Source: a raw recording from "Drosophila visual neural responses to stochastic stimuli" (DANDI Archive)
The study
The authors image neurons of the motion-detection circuit in the optic lobe of living fruit flies by two-photon microscopy while the flies view visual stimuli. They alter ion channel expression in single cell types to ask how the timing of excitatory and inhibitory inputs relates to the speed tuning of motion detection.

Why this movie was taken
It is one of many recordings collected to measure the responses of individual cell types. This is a female control fly with no manipulation listed (Mi1_GC6f). Mi1 neurons, excitatory medulla inputs to the direction-selective T4 cells, express GCaMP6f (brighter when calcium rises; excitation 930 nm). One grey fluorescence panel. The clip runs 0 to 59.69 s in 195 frames, each the average of 4 raw frames (raw frames 3161-3940 of 10105), about 0.31 s per frame; times assume 13 Hz, although a series header says 3 Hz. Averaging hides faster changes. The stored frames appear already motion-corrected, so jumps or black margins may remain; 1 px smoothing, fixed contrast, no bleaching correction. Horizontal stripes or uniform flicker are probably stray stimulus light. The scale and the stimulus shown during the clip are not recorded; orientation may be rotated or mirrored. No structures are labelled. The clip was not chosen for its content and may be uneventful.

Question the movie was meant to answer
Does calcium in Mi1 neurons of a control fly change over time during a visual stimulus session, and if so where and how fast?

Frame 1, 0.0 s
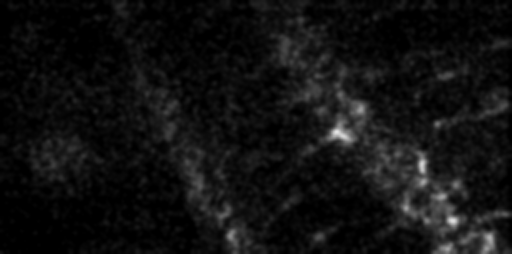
Mi1 neurons carry brightness increments through the medulla of the fly's optic lobe. From other work, each retinotopic column holds one Mi1 cell, whose neurite runs through the medulla with arbors in layers M1, M5 and M9/10 [PMC5991427]. It receives L1's glutamate on its M1 and M5 dendrites, and its output region lies in M9/10, where it excites T4 [PMC6845231]. Light lowers that glutamate and so relieves inhibition through GluClα, but GABA acting through Rdl also shapes the ON response [PMC6845231]. This control fly supplies the unmanipulated calcium response against which altered channel expression can be judged.

Here the arbors of neighbouring columns form two oblique strata, joined by faint stretches of neurite running across the gap. The rounded patch beyond the dimmer stratum is probably an Mi1 cell body: a thin fibre, too faint for a single frame, leaves it and enters that stratum, and medulla cell bodies lie in the cortex around the neuropil [PMC5991427]. The dimmer stratum is therefore probably M1 and the brighter one M5, with the neurites beyond M5 heading for M9/10, out of view. These are mainly input layers, so output onto T4 is not watched directly.

GCaMP6f signal is modest and patchy, strongest at a neurite's junction with M5. One frame cannot separate higher calcium from denser membrane, more indicator or better focus.

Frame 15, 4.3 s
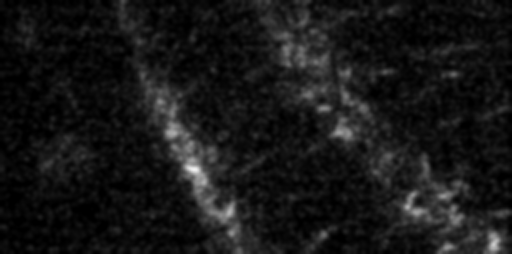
Mi1 arbors in the dimmer stratum, probably M1, raise their calcium together late in this interval. GCaMP6f signal there wavers at a low level, with a small rise at 0.6 s, then roughly doubles between 3.7 and 4.3 s along several neighbouring columns. The probable M5 arbors rise only slightly, by roughly a quarter at the junction. The hooked arbor in the brightening stratum keeps its shape, so a calcium rise is more likely than a new structure entering focus.

The faint stripes of stray screen light change to a fine, regular pattern at about 3.7 s, just before the climb, so the visual stimulus probably changed then. A response within about half a second fits visual drive depolarizing Mi1 and opening voltage-gated calcium channels in its arbors. Mi1 would be expected to do this when light increases, but the stripes do not say whether the screen became brighter or darker.

The M5 junction dims during the first second, along with its attached neurite. The tissue also shifts in those first frames, so a small change of focus is the likelier cause.

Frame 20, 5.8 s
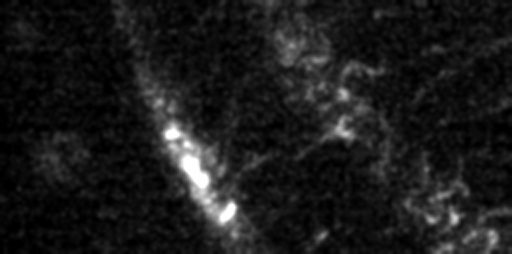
Mi1 arbors in the probable M1 layer keep raising their calcium, and the rise concentrates in a few neighbouring columns. GCaMP6f signal jumps by 4.6 s in three varicosity clusters, including the hooked arbor, holds roughly steady with small dips to 5.2 s, then steps up again by 5.8 s, about two seconds after the stray light changed pattern. The middle columns now stand about four times above their level before the rise. The same layer farther along its upper stretch rises much less, so the response is local, probably because those columns view a different part of the scene or carry less indicator.

GCaMP6f normally decays within a few hundred milliseconds, so a rise lasting over a second implies continuing or repeated calcium entry, consistent with depolarization sustained while the screen stays in one state.

The probable M5 arbors brighten too, but only by about a fifth. At 5.8 s their loops and a connecting neurite look different, suggesting a small focal shift that may inflate the last step; the earlier jump, before that change, supports calcium.

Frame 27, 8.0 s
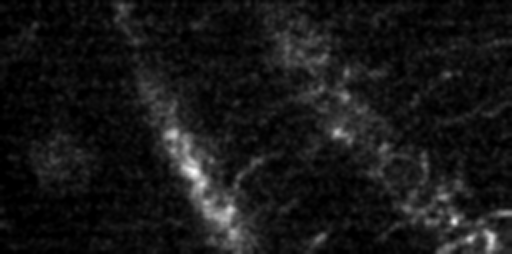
Mi1 arbors in the probable M1 layer come down from their calcium peak, but not smoothly. GCaMP6f signal in the varicosity clusters and hooked arbor falls by about a third over a second to 6.8 s, recovers by 7.4 s, then drops again by 8.0 s, leaving the clusters dimmer but still about three times above their earlier low. Falls this fast fit GCaMP6f decay as calcium is pumped out and buffered, and the rebound would fit a second bout of calcium entry. The fine stray-light pattern continues throughout, so the wavering happens while the screen stays in one state, like a peak settling toward a plateau. In other work, Mi1 calcium during a 5 s light flash also peaks and then decays to a plateau [PMC6845231].

The M5 junction follows a somewhat different course, brightening from 6.2 to 6.8 s and fading afterward. Focus is a rival explanation for these small swings: the neurite approaching the hooked arbor looks straighter at both bright moments and more bent in between, and by 8.0 s a ring-like profile emerges among the M5 arbors. Movement through the focal plane therefore probably contributes to them.

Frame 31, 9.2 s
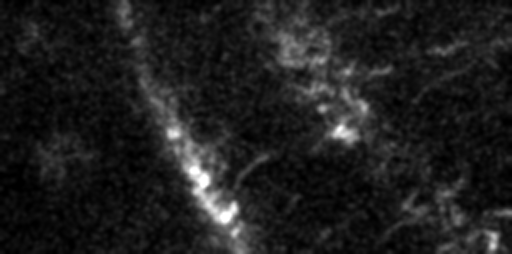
Mi1 arbors in the two layers now brighten over the same second, which fits renewed calcium entry into cells that stay depolarized, but the tissue is also moving. GCaMP6f signal at the M5 junction climbs from 8.0 to 8.6 s and then stays high, while neighbouring M5 arbors farther along the layer brighten mainly by 9.2 s. The probable M1 varicosities and hooked arbor recover more gradually, becoming brightest at the end, when the hooked arbor is nearly back to its first peak. At 8.6 s a thin neurite can be followed almost continuously from the junction toward the hooked arbor, suggesting that one Mi1 neurite links the two layers and that the paired brightening occurs within one cell.

Focus clearly shifts: the ring-like profile is gone by 8.6 s, and the M5 arbors at the other end of the layer fade as the junction brightens, as a tilting plane would produce. However, the junction stays bright at 9.2 s although the neurite looks bent again, so straightness of the neurite does not predict its brightness. Calcium entry probably contributes most, since both ends of the linked neurite rise.

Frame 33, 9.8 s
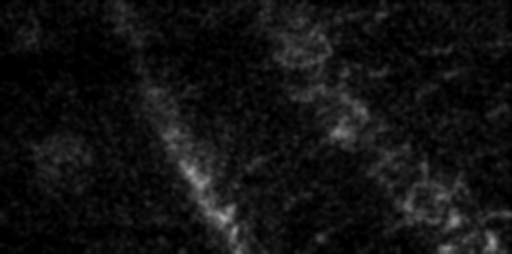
Mi1 arbors in both layers lose signal together within about 0.6 s, most likely because their visual drive has just changed and calcium is being cleared. The stray screen light gives up its fine stripe pattern at about 9.2 s, after about five seconds, and the fall begins at once. GCaMP6f signal in the probable M1 varicosities drops by 9.5 s, with the uppermost bright one fading into its surroundings, and falls to about half of its 9.2 s level by 9.8 s. The hooked arbor dims but keeps its outline. The M5 junction fades in parallel, also losing about half its signal, as expected if the two arbors share one cell's depolarization.

Movement may add to the fall. The thin neurite near the hooked arbor is already breaking up at 9.5 s, and the ring-like M5 profile returns at 9.8 s while other arbors dim. The probable cell body does not dim with them, arguing against a simple loss of illumination.

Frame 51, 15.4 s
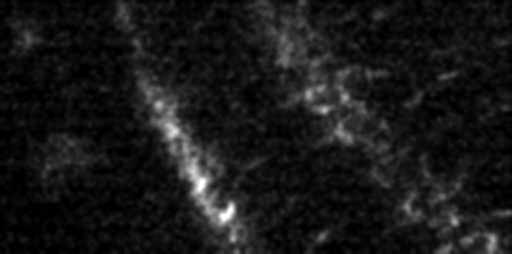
Mi1 arbors in the probable M1 layer fall to a low, then refill with calcium over about four seconds, and the upper columns take a larger part than before. GCaMP6f signal there is weak at 10.8 and 11.7 s, partly returns at 12.6 s with the hooked arbor leading, and pauses at 13.5 s. It then climbs through 14.5 s to 15.4 s. The upper columns, less active at 5.8 s, now reach their highest level so far, so they do not simply lack indicator; the middle columns are still at only about two thirds of their 5.8 s level.

The main climb begins soon after the stray light returns to its fine stripe pattern at about 13.6 s. That is some ten seconds after it first appeared, so the screen probably alternates between two states and Mi1 depolarizes in one of them. The small rise at 12.6 s precedes the switch and needs another cause, such as movement or spontaneous activity.

The probable M5 arbors follow only weakly: one curved arbor peaks near 12.6 s and then fades, while loops sharpen beside the junction at 15.4 s. Focus is therefore still shifting, but a rise this large and widespread favours calcium as the main contributor.

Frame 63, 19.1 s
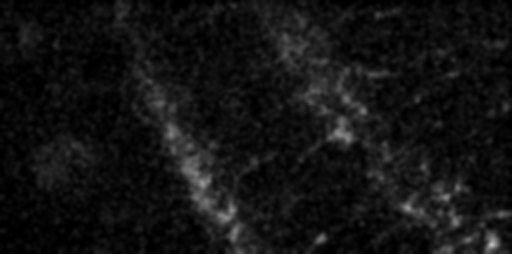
Mi1 arbors in the probable M1 layer reach a calcium peak and then clear it, but neighbouring columns do so on different schedules. GCaMP6f signal in the middle varicosities and hooked arbor is highest at 16.0 s, drops sharply by 16.6 s and reaches a low at 17.5 to 17.8 s. The upper columns instead stay near their maximum until 17.2 s and only then fall. Signal rebounds in the middle varicosities at 18.5 s, then falls again by 19.1 s. The neurite reaching the hooked arbor stays distinct at 17.2 s while the middle columns dim, so loss of focus alone is a poor explanation for the first fall. Because the fine stray light persists through it, it probably reflects a response decaying while the screen stays in one state. The last fall comes as that pattern ends, near 18.8 s, and also affects the neurite and M5 junction, as a drop in drive to whole cells would.

At 17.8 s a varicosity just beyond the hooked arbor flares to more than twice its usual brightness while its neighbours are near their low. That would fit a column responding on its own schedule, though a focal shift could also expose it. The M5 junction brightens at 16.0 s and again at 17.8 to 18.5 s, only partly in step with M1.

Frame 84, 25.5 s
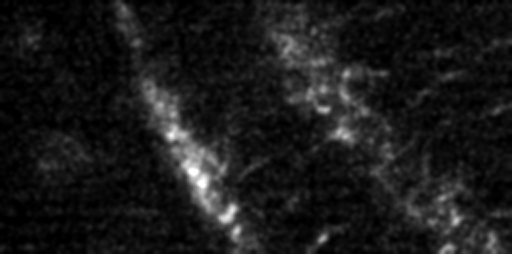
Mi1 arbors in the probable M1 layer stay low for about four seconds, then refill with calcium in roughly two. GCaMP6f signal remains weak from 20.3 to 23.4 s apart from a brief lift at 22.5 s. By 24.6 s the upper columns lead the recovery while the hooked arbor lags, and by 25.5 s the middle varicosities and hooked arbor are bright too. The upper columns also led the two earlier large rises, so columns seem to differ in how fast they respond, though a tilting focal plane could mimic part of this.

The stray light turns to fine stripes again at about 23.7 s, ten seconds after the last time, and the rise follows within a second. This fits a screen alternating between two states for about five seconds each, as in other work with 5 s light and dark flashes [PMC6845231]. Which state is bright is unclear. In two other control flies most responding Mi1 arbors brighten in the opposite state, so these cells may be rising when the screen darkens, perhaps because they view its surround.

The M5 junction recovers by 24.6 s but does not share the final surge. Loops sharpen beside it at 25.5 s, so focus may contribute. The probable cell body does not brighten, arguing against a general illumination change.

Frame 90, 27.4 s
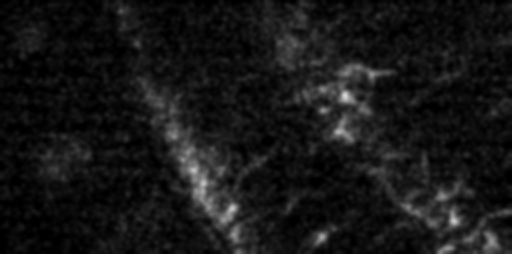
Mi1 arbors in the probable M1 layer hold high calcium for about 1.6 s, then lose signal abruptly. GCaMP6f signal grows in the middle varicosities and hooked arbor through 26.2 s, while the uppermost columns are already fading. It dips at 26.5 s, rebounds at 26.8 s, eases at 27.1 s and drops steeply by 27.4 s. A plateau outlasting GCaMP6f decay implies continued or repeated calcium entry, probably because the drive persists while the screen stays in one state.

Neither short drop need be a calcium event. At 26.5 s the M5 arbors and the probable cell body dim as well. At 27.4 s the M5 junction and loops lose about a third of their signal as M1 loses about two fifths, and the cell body fades too, while the stray-light pattern does not change. A shared loss this abrupt, with the far M5 arbors changing separately, fits a brief shift of focus at least as well as calcium clearance.

One M5 varicosity near the junction brightens mainly at 26.8 to 27.1 s, after the M1 arbors first peak, so the layers do not change exactly in step.

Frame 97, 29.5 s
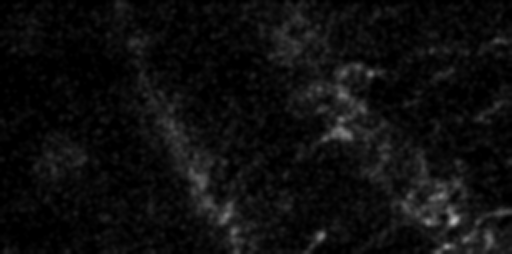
Mi1 arbors in the probable M1 layer hold an intermediate calcium level for about a second and then clear it as their drive ends. GCaMP6f signal recovers slightly in the middle varicosities by 27.7 s, the hooked arbor creeps up to 28.6 s, and both stay fairly bright until then. Calcium has therefore been elevated for about four seconds since the rise at 24.6 s, with the drop at 27.4 s only a step within it, fitting prolonged or repeated depolarization.

From 28.9 to 29.5 s signal drains from all visible M1 columns, to about a third of its 28.6 s level in the middle ones. The fine stray-light pattern ends at about 28.9 s, so the fall is probably a response to the screen changing state, with extrusion clearing calcium once entry wanes. The M5 junction holds nearly steady through 29.2 s while the M1 arbors are already fading, which argues against a uniform loss of light. The last step is weaker evidence: the junction, neurite and background fade too, and a ring-like M5 profile returns, so focus, and perhaps less stray light, contribute.

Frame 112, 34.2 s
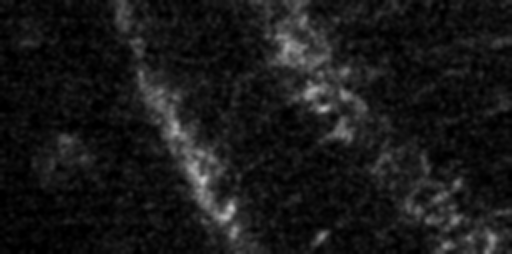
Mi1 arbors in the probable M1 layer make a small, short calcium rise, stay low for about two seconds, and then refill abruptly. GCaMP6f signal lifts modestly in the middle varicosities and hooked arbor at 30.2 s, has faded by 32.0 s and is weak at 33.2 s. By 34.2 s it has jumped to about three times that level across upper, middle and hooked arbors. The stray light returns to fine stripes at about 33.8 s, ten seconds after the last time, and the surge follows within half a second, supporting a repeating visual drive. The upper columns again respond fastest in relative terms, already near their usual response level, while the middle and hooked arbors are at about half of their earlier peaks.

The M5 arbors beyond the junction brighten near 31.7 to 32.0 s while M1 is low, then are dimmer at 34.2 s as M5 loops on its other side brighten. A tilting focus could explain this exchange, and may add to the M1 surge. Background light also looks raised at 32.6 s without an M1 rise, so the stripe pattern is a better guide to the screen than total background.

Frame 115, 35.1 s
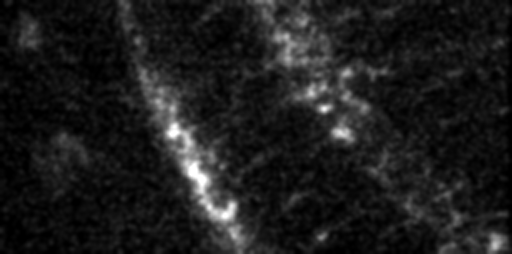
Mi1 arbors in the probable M1 layer hold an intermediate calcium level for about 0.6 s, then take a second, steeper step. GCaMP6f signal hardly grows through 34.8 s, then rises by about half at 35.1 s in the middle varicosities and hooked arbor, though they stay below their 5.8 s level. The upper columns brighten in the same step to match their highest level so far, with only the extreme upper end remaining dim. A step across most visible columns would fit a fresh bout of calcium entry while the screen stays in one state.

Varicosities beside the M5 junction brighten in the same step, but loops farther along have already faded and different neurite segments enter view, so a tilting focus may inflate the rise.

A second patch brightens beyond the M1 arbors, and the older one looks rounder with a dim centre at 34.8 s, as cytoplasmic indicator around a nucleus would look. Both are probably Mi1 cell bodies in the cortex outside M1, and their rise along with the arbors would fit depolarization reaching the soma.

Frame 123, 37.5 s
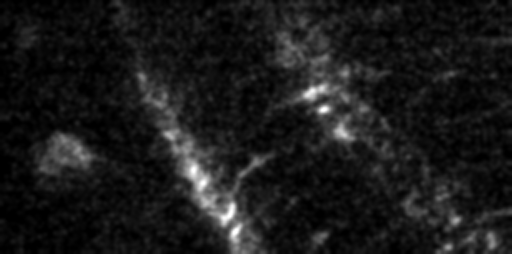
Mi1 arbors in the probable M1 layer reach one of their strongest calcium levels, and the cell body beyond them brightens with a delay. GCaMP6f signal strengthens by 35.4 s, dips at 35.7 s, surges at 36.3 s to about the level of the 5.8 s peak, and declines unevenly to 37.5 s. That rebound would fit renewed calcium entry, although M5 arbors dim and recover around the dip too, so focus may exaggerate it.

The cell body joined to this layer by a thin fibre reaches about three and a half times its usual signal at 37.2 s, roughly a second after the arbors peak. It keeps a compact, rounded outline, and the neurite leaving the hooked arbor brightens at the same time. This is far more than it changed during the earlier surges, so calcium probably rose in the soma as depolarization spread along the cell-body fibre, where a slow rise and decay would be expected of its large volume. Some tilt in focus remains likely, since the second cell body had already peaked at 35.4 s and fades, and a soma moving into the plane would also brighten.

The later M1 decline fits calcium extrusion better than lost light, because the cell body, the neurite and M5 varicosities near the junction stay bright.

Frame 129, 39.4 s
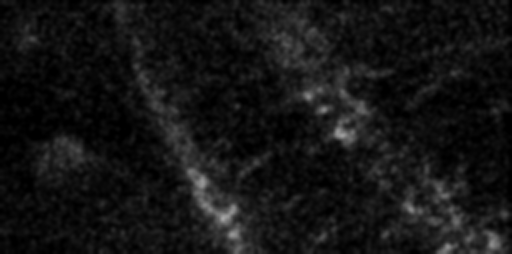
Mi1 arbors in the probable M1 layer hold intermediate calcium for another 1.6 s and then lose much of their signal in one step. The GCaMP6f signal dips slightly at 38.2 s and partly recovers in the hooked arbor and middle columns by 38.8 s, while the upper columns thin out. Elevated signal has thus lasted about five seconds since 34.2 s, which fits depolarization sustained for as long as the screen stays in one state. The cell body declines steadily throughout, reaching about a third of its peak by 39.4 s.

The abrupt fall at 39.4 s, to about half in the middle columns, follows the end of the fine stray-light pattern at about 39.1 s. Falls in the same place relative to the screen occurred near 9.5, 19.1 and 29.2 s, so calcium clearance after a change of drive is the likeliest cause. The attached neurite breaks up from 39.1 s and the ring-like M5 profile returns as arbors farther along that layer sharpen, so movement may add to it; but that profile also appears at other times, so movement alone is unlikely to set the rhythm.

The M5 junction stays nearly level until 38.8 s and fades only as M1 does.

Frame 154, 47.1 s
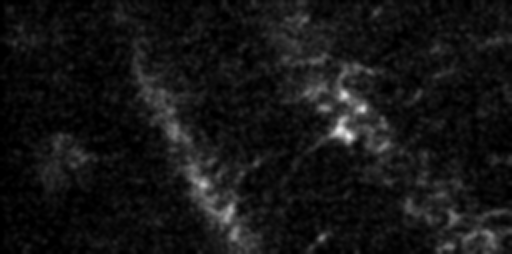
Mi1 arbors clear calcium to a low over about four seconds, then refill only weakly, this time more in M5 than in M1. GCaMP6f signal in the probable M1 layer sinks through 41.8 s, is still near background at 43.1 s, rises along many columns by 44.6 s, and stays raised, though somewhat lower, at 47.1 s. In the middle columns this is only about a third of the earlier peaks. The rise comes as the fine stray-light pattern returns at about 43.7 s, so the ten-second rhythm continues and repeated visual drive remains the likeliest cause, but the response to it has become smaller. Adaptation, movement to a slightly different plane or a changed internal state could all reduce it.

Varicosities around the M5 junction fall and rise too, but keep brightening through 47.1 s, to nearly the level they reached in the earlier surges. That could reflect slower calcium build-up in this layer, yet the junction's neurite sharpens as well, so focus probably helps. Far M5 arbors, which belong to other columns, change little.

The probable cell body returns to its usual faint level.

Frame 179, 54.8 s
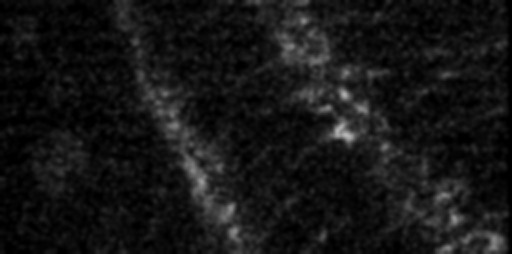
Mi1 arbors in the probable M1 layer make a second, stronger calcium surge late in the screen's fine-stripe state, clear most of it within about 1.2 s, and begin another rise at the end. From 48.0 to 48.6 s the GCaMP6f signal is high in the middle varicosities and hooked arbor, far more than in the upper columns. Stronger drive local to those columns would fit. It falls as the stray-light pattern changes, near 48.9 s, as in earlier cycles. After 49.5 s the signal lingers at intermediate levels, with a brief lift at 52.9 s, then sinks from 53.5 s.

By 54.8 s the upper and middle columns recover moderately, soon after the fine pattern returns at about 54.2 s and about ten seconds after the 44.6 s rise. The low at 53.5 s is weaker evidence for calcium clearance, because the M5 junction dims too and a thin neurite appears along the layer, suggesting a focal shift.

The M5 junction stays bright through the M1 surge, apart from a brief dip at 48.3 s, peaks at 48.9 s when M1 is already falling, and then fades over about two seconds. This lag supports a slower rise and decay of calcium in M5, though focus could contribute.

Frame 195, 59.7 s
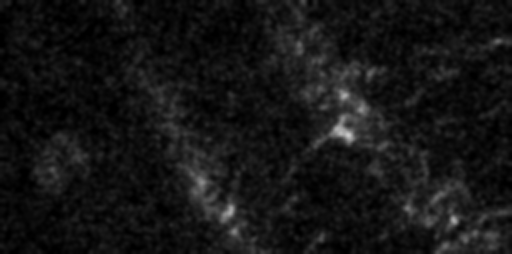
Mi1 arbors in the probable M1 layer complete the rise begun at 54.8 s in two separate calcium peaks, then clear most of it by the end. GCaMP6f signal climbs steeply at 55.7 s and peaks at 56.0 to 56.3 s in the hooked arbor and a middle varicosity, while the upper columns fade from 56.0 s. It falls by about a third to 57.2 s, rebounds at 57.5 s to nearly the first peak, and drops to a low level by 58.2 s, with a small lift near 59 s before 59.7 s. This sixth surge follows the fine stray-light pattern by one to two seconds, keeping the ten-second rhythm, but reaches little more than half of the strongest surges in the middle columns.

The M5 junction climbs more slowly, is brightest in the whole clip at 57.8 s, when M1 is already falling, and stays bright through 59.4 s. Lost light therefore cannot explain the M1 fall, and calcium extrusion is likely, though tilt could still contribute. The later M5 peak again suggests slower calcium handling or different inputs in that layer.

The probable cell body ends as a rounded profile with a dimmer centre, as cytoplasmic indicator around a nucleus would look, and does not repeat its large rise.

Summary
Mi1 neurons relay brightness increments through the medulla. From other work, they receive L1's glutamate on dendrites in M1 and M5 and excite T4 from M9/10; GluClα and the GABA receptor Rdl both shape their ON response [PMC6845231]. In this control fly, a probable cell body sends a fibre into the hooked-arbor layer, which makes that layer M1 and the other M5; the output layer is out of view. M1 arbors repeatedly gained and lost calcium. Each rise followed a change in the stray screen light, near 3.7, 13.6, 23.7, 33.8, 43.7 and 54.2 s, and most of the elevated signal ended as the pattern changed back about five seconds later. The screen therefore probably alternated between two states every five seconds, and Mi1 was driven in one of them. M5 arbors of the same columns rose too, but less and often later; M5 arbors of the far columns barely changed. The last two surges were weaker in M1. Small focal shifts altered both layers but did not follow the rhythm.

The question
Yes, calcium changes over time, in step with the visual stimulus. It changes most in the middle columns and hooked arbor of M1. Averaged over the first five cycles, the middle columns begin to rise within about half a second of the switch, peak near 2.5 s at about 3.5 times the starting level, stay raised for about five seconds and fall within about 1.5 s of the switch back. The M5 junction reaches about 1.9 times. Whether the effective state was light or dark is not recorded. In two other control flies most responding Mi1 arbors were brighter in the opposite state, and one of these flies also contained some cells of each kind, so an ON response cannot be assumed here. Frame averaging, saturated peaks and focal shifts limit exact kinetics.

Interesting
First, these cells respond in the screen state opposite to most arbors in two other controls. They may view a region beside the screen and be driven through their surround, or the stripe pattern may not mark the same state in every recording; confidence in the mismatch is moderate, in its cause low. Mapping receptive fields with a recorded stimulus would decide.

Second, M5 changes less than M1 and often peaks later, as at 48.9 and 57.8 s, although a neurite links the two. Local channels or inputs could do this; confidence is moderate for the smaller change and low for the delay, because tilt could contribute. Volumetric imaging with a calcium-insensitive red marker would test it.

Third, the upper M1 columns start before the hooked arbor in all six cycles, by about 0.2 to 2 s, and the cell body brightened strongly only once, at 37.2 s. The first suggests that columns differ in drive or speed, and the second that a strong depolarization can reach the soma; confidence is moderate for the order and low for the soma, which focus could also brighten. Following single identified cells through many timed flashes would test both.

